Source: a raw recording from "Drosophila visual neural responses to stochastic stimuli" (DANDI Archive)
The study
The authors change ion channel expression in single neuron types of the motion-detection circuit in the fly optic lobe, and ask how the timing of excitatory and inhibitory inputs to the direction-selective T4 and T5 cells bears on speed tuning. Mi1 is one of the excitatory inputs to T4.

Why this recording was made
It is one of many, from flies with altered channels in Mi1 and from controls, collected to compare visual responses. This is a living female Drosophila melanogaster with RNAi against the sodium channel para in Mi1. Two-photon imaging (930 nm) shows GCaMP6f in Mi1 neurons, brighter when calcium rises. One panel. Visual stimuli were used in the session, but what was shown during this clip is not stored. Horizontal stripes or uniform background flicker are probably stray stimulus light. The clip is an excerpt (raw frames 1811-2590 of 11577), 0 to 59.69 s, 195 frames, each averaging 4 raw frames (about 0.31 s), so faster changes are blurred. Times assume 13 Hz; the series header says 3 Hz, taken to be an error. Frames appear already motion-corrected, so black margins and jumps may occur; bleaching was not corrected. 1 px smoothing, fixed contrast, gamma 0.9, enlarged 2x; orientation uncertain, scale not recorded. The clip was not chosen for its content and may be uneventful.
Question for this clip: does fluorescence in the Mi1 neurons change over the minute, and if so where, when, and together or separately across the labelled area?

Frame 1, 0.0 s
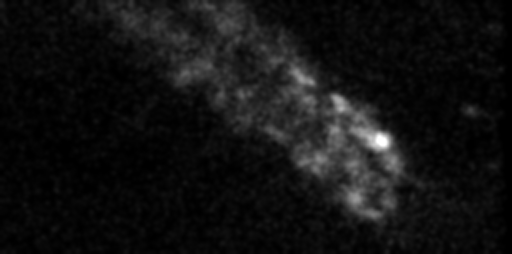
Mi1 neurons are columnar cells of the fly medulla, one per visual column, so neighbouring cells look at neighbouring points in space. In other work, each receives its main input from L1, and driving L1 lowers Mi1 calcium (PMC6079023). Light reduces that glutamatergic inhibition, so Mi1 depolarises to brightening, calcium enters, and its proximal medulla terminals release acetylcholine onto T4 dendrites. The inversion is not L1's alone: GABA receptors contribute, and Mi1 keeps its ON responses when its own glutamate-gated chloride channel is removed (PMC6845231). Mi1 signals largely with graded potentials, but voltage-gated sodium channels could still amplify or speed them. Para is the fly's only classical voltage-gated sodium channel gene, so knocking it down here asks whether that current shapes the timing of Mi1's drive to T4.

At the start, the Mi1 arbors form an oblique band of neuropil with uneven GCaMP6f signal. The patches are probably arbors or terminals of neighbouring columns, in places along the band's two margins with a dimmer core; the medulla layer cannot be assigned from this view. One compact site on the margin near the band's tapered end far outshines the rest. It could be a varicosity high in calcium, or simply a thick, strongly expressing process. A single frame cannot separate activity from indicator amount, so whether the population is resting or active here is open; changes over time will decide.

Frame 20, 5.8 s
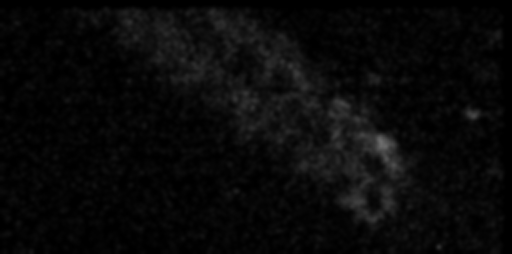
Calcium in the Mi1 population is already raised when the clip opens and fluctuates together along the band before draining away. GCaMP6f signal near the tapered end wavers by about a fifth until 1.8 s, halves by 3.1 s, returns to its opening level for one sample at 3.4 s, then wanes to about a third of that level by 5.8 s. Arbors farther along follow, although their 3.4 s rebound is weaker.

A shared change fits a common input: if the screen dimmed, L1 would release more glutamate and inhibit many Mi1 cells at once, and GCaMP6f is fast enough to follow. The stimulus is unknown, so this remains a guess. The brightest site fades too, so high expression alone cannot explain it.

Brain movement complicates the last part. The tissue slides sideways during the 4.6 s sample, smearing the arbors and doubling the isolated spot outside the band, and alignment has shifted by 5.8 s. Sideways blur redistributes signal rather than removing it, however, and at 5.8 s the spot has its usual strength while the ring of arbors at the tapered end is still recognisable. Lost excitation light is therefore unlikely, and a real calcium fall is the better reading, with some local defocus not excluded.

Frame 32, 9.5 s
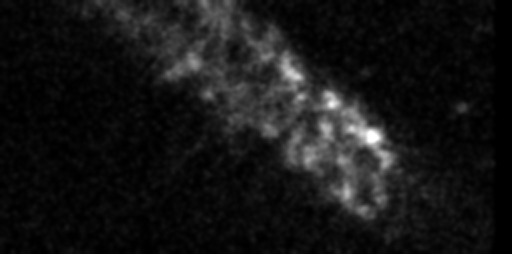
The Mi1 population probably regains calcium here in uneven, largely shared steps. GCaMP6f signal rises by 6.5 s, slips back at 7.1 s, climbs through 7.7 and 8.3 s, drops across the band by nearly a third at 8.9 s, then reaches its interval high at 9.5 s, more than three times the 5.8 s low. Margin varicosities and interior arbors change together, and arbors farther along the band rise nearly threefold as well, which suggests common drive to most labelled columns.

Both the dip at 8.9 s and the overall recovery favour calcium. The same varicosities stay resolved while they dim, and the isolated spot holds its strength through the dip and at the 9.5 s high, so defocus or a change in excitation explains neither well. Fine arbor detail is clearer at 9.5 s, but brighter arbors are expected to look clearer.

Changing luminance relayed through L1 could drive such swings, but that is a guess. If they are calcium, Mi1 remains responsive despite para RNAi, though knockdown strength is unknown.

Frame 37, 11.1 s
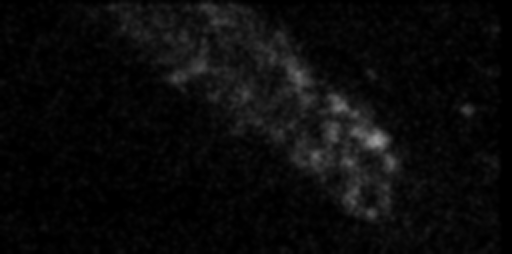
Calcium across the Mi1 population probably falls, rebounds once and falls again, as shared drive to many columns rises and is withdrawn. GCaMP6f signal drops from its 9.5 s high through 9.8 to 10.2 s, recovers strongly at 10.5 s, then falls to its interval low at 11.1 s. Margin varicosities and interior arbors move together, with no visible spread along the band, as expected from common input rather than signals passing between columns.

The low at 11.1 s favours calcium: the same varicosities and the ring of arbors at the tapered end stay recognisable while dim, and the isolated spot persists. The swings at 10.2 and 10.8 s are weaker evidence, because arbor detail blurs as the tissue shifts.

With the earlier highs, peaks now fall roughly a second apart, perhaps following a fluctuating luminance stimulus, though averaging could hide faster cycles. Such quick reversals suit graded modulation that survives para RNAi, but without a control they cannot reveal altered timing.

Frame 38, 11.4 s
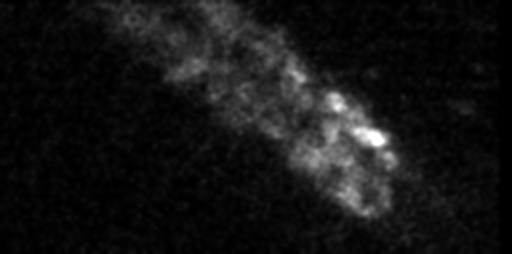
Mi1 arbors near the band's tapered end brighten about 2.5-fold in roughly 0.3 s, and those farther along about double, a second after the 10.5 s peak. If this is calcium, many columns depolarised almost together, as a release from L1 inhibition could produce, and GCaMP6f is fast enough to follow. The main varicosities stay in place, and the brightest now saturates, so its peak cannot be measured.

Brain movement probably smears this sample. Diffuse signal fills in between arbors that were separate patches, and the isolated spot, clear at 11.1 s, is unusually faint and spread out. Sideways smear, however, should not raise the signal averaged over the whole tapered end, and the spot held steady at the 9.5 s high, so a depth shift does not regularly accompany Mi1 highs. Calcium is therefore the better reading, with some of this step possibly inflated.

The brief spacing of peaks could reflect a fluctuating visual input or an internal rhythm; without a control this rebound says little about how Mi1 signals with less para.

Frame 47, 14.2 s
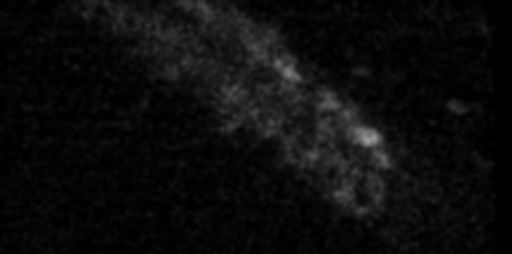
Calcium across the Mi1 population most likely peaks at 11.7 s and falls quickly, losing more than half of the tapered-end signal by 12.6 s, then lingers and ebbs to 14.2 s. At the peak the arbors are both bright and sharply resolved and the isolated spot has its usual strength, which weakens a depth-shift reading of the 11.4 s rebound.

GCaMP6f signal falls along the whole band by 12.6 s, a little less in arbors farther along. The ring of arbors stays resolved, so falling calcium fits. At 12.9 s the brightest varicosity brightens again almost to saturation while the arbors around it barely recover, so this site does not simply drain with its neighbours; it may belong to a separately driven cell, or a slight tilt may favour it. Some detail blurs by 14.2 s, so movement may exaggerate the last drop.

In vitro, GCaMP6-type indicators decay at roughly 1 to 5 per second at 20 °C (PMC5138832). The first fall, with a time constant near 1 s, could thus follow an abrupt loss of drive slowed partly by the indicator, while the later plateau points to drive continuing at a lower level. Para's contribution cannot be judged without a control.

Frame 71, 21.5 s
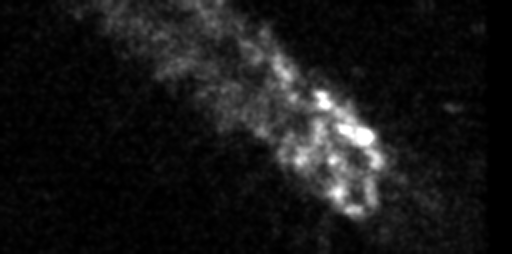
Mi1 calcium probably makes several brief rises here rather than resting, and the later ones build mainly in the columns near the tapered end. GCaMP6f signal recovers along the whole band by 15.1 s, sinks to a deep low at 16.3 s, then nearly doubles in the tapered end between 16.6 and 16.9 s. Further peaks follow at 18.8 and 20.0 s, each separated by a dip of about a third to two fifths, before a surge at 21.5 s saturates the brightest varicosities.

The 16.3 s low is exaggerated by blur, but the 16.6 to 16.9 s jump favours calcium: the ring of arbors and margin varicosities are resolved on both sides and the isolated spot changes little. The spot also stays within its usual range at 21.5 s, so a depth shift is a poor explanation for the surge.

From 15.1 to 21.5 s the tapered end doubles while arbors farther along rise by only about a fifth. This unevenness qualifies my earlier picture of columns moving together. Because each Mi1 views its own point in space, some columns may be driven more strongly by this part of the visual input, though a tilted focal plane could contribute.

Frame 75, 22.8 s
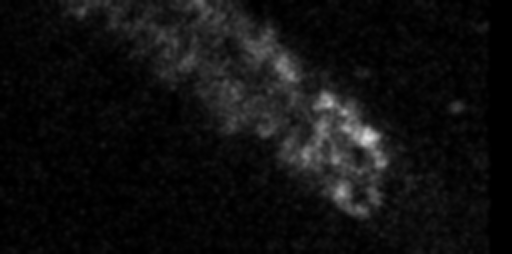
Mi1 calcium near the band's tapered end probably holds high for about 0.7 s, then falls quickly as excitatory drive is withdrawn or inhibition returns. GCaMP6f signal stays strong through 22.2 s, with the brightest varicosity still saturated, then drops by 22.5 s and again by 22.8 s, losing nearly half in about 0.6 s. At 22.5 s the margin varicosities and the ring of arbors dim together while still resolved, which favours falling calcium. Arbors farther along the band lose only about a third over the same time.

The fall has a time constant near 1 s, much like the fast part of the decline after 11.7 s, and is within reach of an indicator following an abrupt loss of drive. The slower fall in the farther arbors could mean that their drive wanes later or that their calcium clears more slowly.

Movement is a minor concern: some arbor detail softens by 22.8 s, but the isolated spot stays within its usual range throughout, so a depth shift is unlikely to account for the loss.

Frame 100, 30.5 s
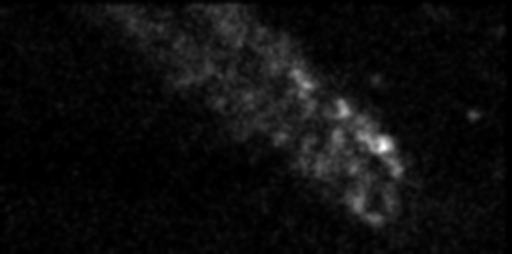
Mi1 calcium near the tapered end probably sinks to a deep low by 27.1 s, then jumps at 28.3 s. Before the low, the regions part company: from 22.8 to 24.6 s the arbors farther along brighten by about a quarter while the tapered end loses about a third. The 24.0 s sample is blurred, but the arbors are clearer at 24.6 s with the difference still present, so columns viewing different points may be driven separately, with tilt as an alternative.

At 25.2 s the brightest varicosity nearly doubles while its neighbours rise by only about a third, then dims again. One Mi1 cell may have been driven separately, but a slightly different plane could also favour that varicosity. The tissue slides sideways at 25.5 and 27.4 s, doubling the isolated spot, so those samples say little.

The 28.3 s jump is the best evidence for calcium here. Tapered-end GCaMP6f signal doubles within one sample, the brightest varicosity nears saturation, the margin varicosities and ring are resolved before and after, and the spot does not brighten. Signal stays high at 28.6 s, falls by 28.9 s, then fluctuates at an intermediate level to 30.5 s, with margin and interior arbors rising and falling together.

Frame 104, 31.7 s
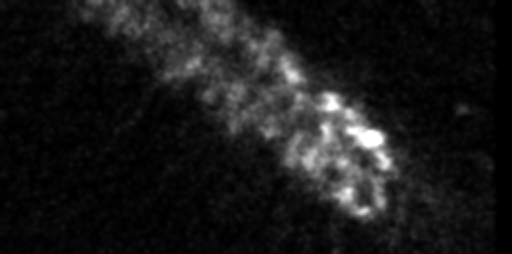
Mi1 calcium probably dips for about half a second and then surges across the labelled columns, as if shared excitatory drive were briefly withdrawn and restored. GCaMP6f signal falls by about two fifths at 30.8 s in margin varicosities and interior arbors alike, stays low at 31.1 s, then climbs to nearly three times the 30.8 s level by 31.4 s and to four times by 31.7 s. In that last step arbors farther along gain proportionally more than the tapered end, so those columns probably respond slightly later.

The surge is good evidence for calcium: the main varicosities and the ring of arbors are resolved at 30.8, 31.4 and 31.7 s, and the isolated spot keeps its usual strength from the dip to the peak, so a depth change is a poor explanation. Only the 31.1 s sample is blurred by movement, and the 30.8 s low does not depend on it. By 31.7 s the brightest varicosity saturates, so its true peak is hidden.

The shape, a dip followed by a steep two-step rise, resembles the one at 11.1 to 11.7 s, which hints at a recurring input.

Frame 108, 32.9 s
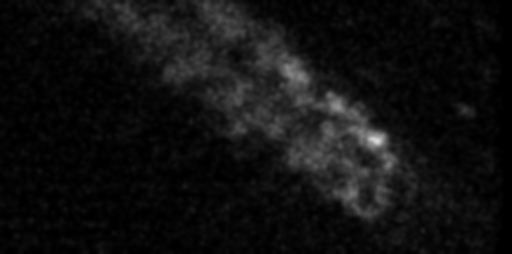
Mi1 calcium probably drains from the tapered-end columns after the 31.7 s peak, as the shared excitatory drive is withdrawn or inhibition returns, while columns farther along hold on longer. Near the tapered end GCaMP6f signal eases slightly by 32.0 s, with the brightest varicosity still saturated, drops by a third of its peak by 32.3 s, almost pauses at 32.6 s, then falls to half the peak by 32.9 s. Margin varicosities and interior arbors dim together. Arbors farther along do not decline at all by 32.0 s and still keep about nine tenths of their peak at 32.6 s, then drop by 32.9 s.

Falling calcium is the better reading through 32.6 s, because the same varicosities and the ring of arbors stay recognisable and the isolated spot changes little. Softer detail at 32.9 s may exaggerate the final step.

The tapered end loses half its signal in about 1.2 s, somewhat slower than GCaMP6f alone would require, so drive probably wanes rather than stopping abruptly. The lag of the farther arbors fits later or slower input to those columns, or slower calcium clearance there.

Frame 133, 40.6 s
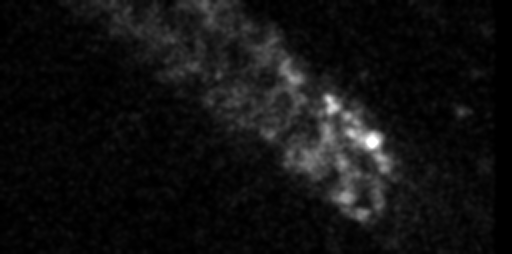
Mi1 calcium probably makes several short rises here, the largest band-wide at 36.9 s, before recovering mainly in the tapered-end columns. Interior arbors keep dimming to 34.2 s, so the decline did not end at 32.9 s. The brightest varicosity and its neighbour toward the tip brighten meanwhile, as at 25.2 s. Separately driven cells could explain this, but so could a tilt favouring that margin.

GCaMP6f signal makes a brief peak at 35.4 s, sinks back at 35.7 to 36.0 s, then climbs to the 36.9 s high along the whole band and loses nearly half by 37.5 s. A second, tapered-end peak follows at 38.5 s. Both highs favour calcium, because the arbor outlines are resolved and the isolated spot persists.

By 39.1 s arbors farther along have fallen to about half their 38.5 s level, while the tapered end loses only a third; the arbors are still resolved, so this low is real even though 39.4 s is softer. By 40.6 s the brightest varicosity saturates and the tapered end regains its 38.5 s level, yet arbors farther along stay somewhat below theirs. With focus apparently matched, this regional difference is harder to blame on depth, and probably reflects local visual input.

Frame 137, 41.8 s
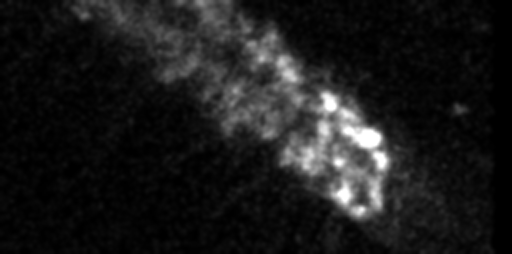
Mi1 calcium probably dips for one sample and then surges across the labelled columns, much as it did around 31 s. GCaMP6f signal near the tapered end holds through 40.9 s, falls by more than a third in margin and interior arbors alike at 41.2 s, then rises about 2.6-fold by 41.5 s. The main varicosities saturate and stay high at 41.8 s, while arbors farther along the band gain a further two fifths, so those columns again seem to peak slightly later.

The surge favours calcium, because the arbors are resolved and the isolated spot remains visible at 41.8 s. The dip is credible too: its rate, a time constant near 0.7 s, is within the decay reported for GCaMP6-type indicators (PMC5138832), the arbors stay recognisable, and the spot hardly changes.

Similar rebounds began at 11.4 and 31.4 s, and a high appeared at 21.5 s, so the largest responses recur about every 10 s. This suggests a repeated visual stimulus better than irregular brain movement, though periodic movement is not excluded, and is a stronger lead than the one-second rhythm I proposed earlier.

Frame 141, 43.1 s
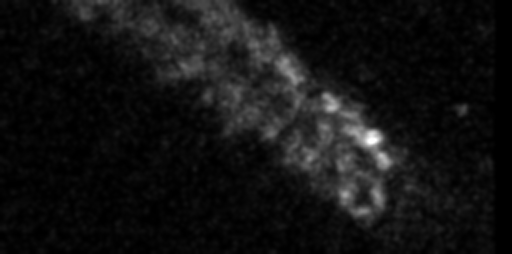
Calcium drains from the tapered-end Mi1 columns over about 1.3 s after the 41.8 s peak, probably as excitatory drive wanes or inhibition returns, while columns farther along hold their calcium for most of that time. Near the tapered end GCaMP6f signal drops by 42.2 s, pauses at 42.5 s, when the lower side of the ring of arbors even brightens slightly, then falls through 42.8 s to about half its peak at 43.1 s. The brightest varicosity stays highest, but saturation hides its early fall.

This is among the clearer calcium declines so far: the margin varicosities and the ring remain resolved at 43.1 s, and the isolated spot persists throughout. Arbors farther along the band stay within a few per cent of their 41.8 s level through 42.8 s and only then drop by about a third. This supports the slight lag I suggested for them. Because the tissue is equally sharp throughout, later or more slowly waning input to those columns, or slower calcium clearance, fits better than tilt.

Similar declines followed the 11.7 and 31.7 s peaks, and a shorter one followed the high near 22 s, which supports a stimulus repeating about every 10 s without proving it.

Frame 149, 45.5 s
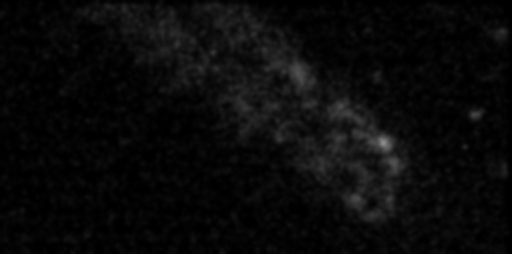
Mi1 calcium probably dips and rebounds along the whole band, then drains to a deep low as drive to the labelled columns wanes. GCaMP6f signal near the tapered end falls to about half its 43.1 s level by 43.7 s, then doubles by 44.0 s, when the margin varicosities and ring of arbors brighten sharply. Arbors farther along nearly double in the same step, so the rebound is shared rather than local, and the decline did not simply end at 43.1 s. The isolated spot keeps its strength and the arbors stay recognisable in the dip, which favours calcium over defocus.

The tapered end then falls by 44.3 s, while arbors farther along hold their level for that sample before declining, the same slight lag as after the 41.8 s peak. By 45.2 s the whole band is dimmer with the ring still recognisable, which favours falling calcium. The brightest varicosity dims by 44.9 s, flickers up at 45.2 s and is dim again by 45.5 s. That last step is weaker evidence, because the tissue shifts and detail softens, but the spot stays clear, so excitation light was not lost.

A low within about four seconds of a large peak also followed the 11.7, 21.5 and 31.7 s highs, in keeping with a repeating stimulus.

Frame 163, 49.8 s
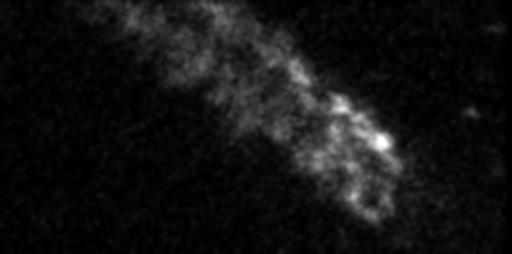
Mi1 calcium probably recovers from the 45.5 s low to a modest high at 47.4 s, ebbs, then rises along the whole band by 49.8 s as shared excitatory drive returns. GCaMP6f signal climbs through 46.2 s, is blurred at 46.5 s, and by 47.4 s has more than doubled from the low in tapered-end and farther arbors alike. It then ebbs to 49.2 s, most in arbors farther along, which fall to less than half of their 47.4 s level. The brightest varicosity looks elongated from 47.7 to 49.2 s, so a small tilt may contribute, but at 48.6 and 49.2 s the arbors are resolved while the regions differ, much as at 39.1 s.

From 49.2 to 49.8 s signal doubles near the tapered end and more than doubles farther along, with the same arbor outlines and an unchanged isolated spot, favouring a real calcium rise.

This high precedes the next surge expected near 51.5 s. Highs at 9.5 and 20.0 s preceded earlier large peaks by a similar interval, and lows at 8.9, 19.4 and 39.1 s fall roughly multiples of 10 s before the 49.2 s low, so a repeating stimulus may contain several brightenings and dimmings. A dip and surge next would strengthen the idea.

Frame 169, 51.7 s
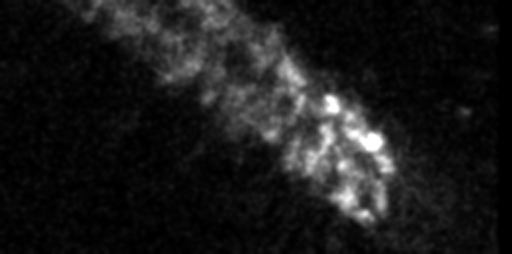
Mi1 calcium probably dips for about half a second and then climbs in steps to a band-wide surge by 51.7 s, the dip and surge I had predicted, as shared excitatory drive is withdrawn and restored. GCaMP6f signal falls by about a third through 50.2 to 50.5 s, partly recovers at 50.8 s, slips at 51.1 s and rises again from 51.4 s. By 51.7 s the brightest varicosities saturate. Arbors farther along the band recover at 50.8 s, stay level to 51.4 s, and gain half again in the last step.

The evidence for calcium is good. Between 50.2 and 51.4 s the same arbor outlines are resolved and the isolated spot stays sharp, yet the tapered-end arbors become much brighter. In the final step arbor detail stays crisp; the spot is somewhat weaker than in the sample before, but within its usual range.

Large highs now fall near 11.7, 21.5, 31.7, 41.8 and 51.7 s, with no comparable one near 1.7 s. This regularity strengthens the case for a repeating visual stimulus, although stimulus records would be needed to exclude an internal or movement rhythm.

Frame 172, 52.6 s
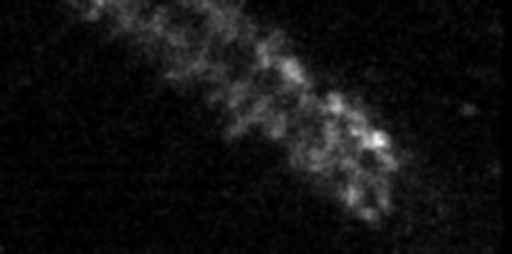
Calcium drains from the Mi1 population within about 0.9 s of the 51.7 s peak, probably as excitatory drive wanes or inhibition returns. GCaMP6f signal in the tapered-end interior arbors drops by about a quarter by 52.0 s, eases more slowly at 52.3 s, then falls again by 52.6 s. Arbors farther along dim only slightly in the first step and lose about a third by 52.6 s, compared with nearly half near the tapered end, so they again trail the decline. The brightest varicosity stays saturated until 52.3 s and only then visibly declines, so its early fall is hidden.

The first drop is good evidence for falling calcium: the main varicosities and the ring of arbors keep their outlines, and the isolated spot does not fade. The last step is weaker, because arbor shapes change and one margin varicosity farther along becomes rounder while holding its signal, as a slight tilt could produce.

The drop, slowing and further fall resemble the declines after 31.7 and 41.8 s, which fits a repeating stimulus.

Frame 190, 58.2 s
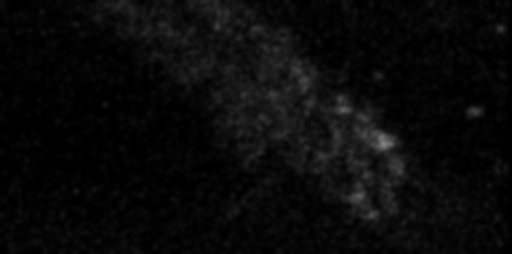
Mi1 calcium probably continues to drain to about 55 s, recovers along the band to a high at 56.6 s, then falls steeply and reaches a deep low by 58.2 s, as shared excitatory drive returns only briefly. From 52.6 to 53.5 s the margin varicosities and the ring of arbors dim while keeping their outlines, which favours falling calcium. Movement blurs 55.1 and 55.7 s. By 56.6 s the brightest varicosity, its margin neighbours and interior arbors are brighter together in recognisable positions, with the isolated spot little changed, so a shared calcium rise fits best.

GCaMP6f signal halves between 56.6 and 57.2 s near the tapered end, while arbors farther along hold to 56.9 s before falling. A small rebound at 57.8 s precedes the 58.2 s low. The isolated spot keeps its strength there, so lost excitation is unlikely. A thin neurite leaving the band, in view since 56.0 s, suggests that the plane has changed slightly, so some of the late fall could be positional.

Highs at 16.9, 36.9 and 47.4 s also came about 5 s after the large peaks. That supports several brightenings within a repeating stimulus, although no counterpart was seen after the high near 22 s.

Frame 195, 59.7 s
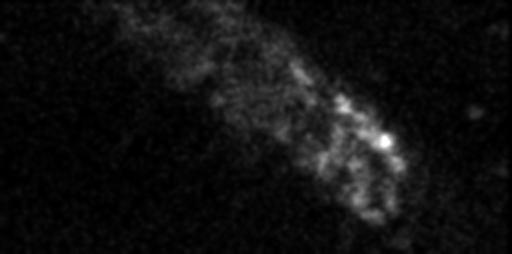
Calcium in the Mi1 population probably rises, falls and rises again within 1.5 s, as shared drive returns, lapses and resumes. GCaMP6f signal recovers first in the tapered-end arbors by 58.5 s, with those farther along following to a band-wide high at 58.8 s. The tapered end eases at 59.1 s while the farther arbors hold, then both drop at 59.4 s and rebound by 59.7 s, nearly doubling near the tapered end and rising by about a quarter farther along.

The easing at 59.1 s is the firmest sign of falling calcium, because arbor outlines persist and the isolated spot changes little. The dip and rebound probably reflect calcium as well: detail softens at 59.4 s, but the ring of arbors is recognisable and the spot keeps its usual strength in all these samples.

The final high fits earlier ones near 9.5, 20.0 and 49.8 s, and the 59.4 s low fits those near 8.9, 19.4, 39.1 and 49.2 s, so smaller features seem to join the large peaks in the roughly 10 s recurrence, though less exactly. Mi1 activity thus looks mostly shared, with the farther arbors often slightly later, while para's contribution remains unknown without a matched control.

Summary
Mi1 neurons are columnar medulla cells. In other work, L1 relays brightening to them by easing glutamatergic inhibition (PMC6079023), with GABA receptors contributing (PMC6845231); Mi1 then depolarises, takes in calcium and excites T4. Here GCaMP6f signal in Mi1 arbors rose and fell repeatedly, with most labelled columns changing together. Large highs, about twice the typical level, came near 11.7, 21.5 to 22.2, 31.7, 41.8 and 51.7 s. Dips came just before at least four of them, and the tapered end then lost about half its signal in 0.6 to 1.3 s. Smaller highs fell between, as at 28.3, 36.9, 44.0, 47.4 and 56.6 s, with deep lows such as 5.8, 16.6, 27.1 and 45.5 s. The pattern repeats about every 10.0 s, as it does in one of two control flies and in another para-RNAi fly from the dataset, so a repeating visual stimulus is the likely driver. Mi1 keeps large calcium signals despite para RNAi, in keeping with graded signalling, but knockdown strength is unknown and flies vary widely. Sideways movement smeared some samples, as at 4.6, 25.5, 27.4 and 55.7 s.

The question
Answered for where and when. Fluorescence changes throughout the minute, mostly together along the band. The tapered end is brightest and shows the largest absolute swings, but arbors farther along change almost as much relative to their own level. They are not perfectly synchronous: the farther arbors trail by roughly 0.1 s on average, most obviously after 41.8 s, when they held steady for 1 s while the tapered end fell. Some regional differences also recur, with the farther arbors relatively weak shortly before each high. The isolated spot does not vary with Mi1, which argues against depth shifts as the main cause. The best evidence for calcium comes where arbors stay resolved: the fall after 11.7 s, the jump from 28.0 to 28.3 s, the surge from 30.8 to 31.7 s, and the fall from 41.8 to 43.1 s. The movie cannot say which light drove these changes, or how para knockdown altered them.

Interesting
Large highs recur about every 10 s, and smaller features between them recur more weakly. No comparable high appears near 1.7 s. I am confident of the recurrence and fairly confident that it is visual, since other flies share the period. Some movement could be locked to the same stimulus. Stimulus logs, recordings in darkness and a calcium-insensitive red marker would settle this.

Brief dips precede several highs, at 11.1, 30.8, 41.2 and 50.5 s. L1 inhibition during a dark phase might be followed by rebound or brightening. Arbors stay resolved in most of these dips, so I am fairly confident that they are real and unsure of their cause. Faster imaging with L1 silenced, or a glutamate sensor on Mi1, would test it.

Arbors farther from the tapered end rise and fall slightly later. A stimulus moving across the eye, slower input to those columns or slower calcium clearance could explain this. The lag is consistent across cycles but shorter than one sample, so its cause is open. Receptive-field mapping at full frame rate, compared with control flies, would help.

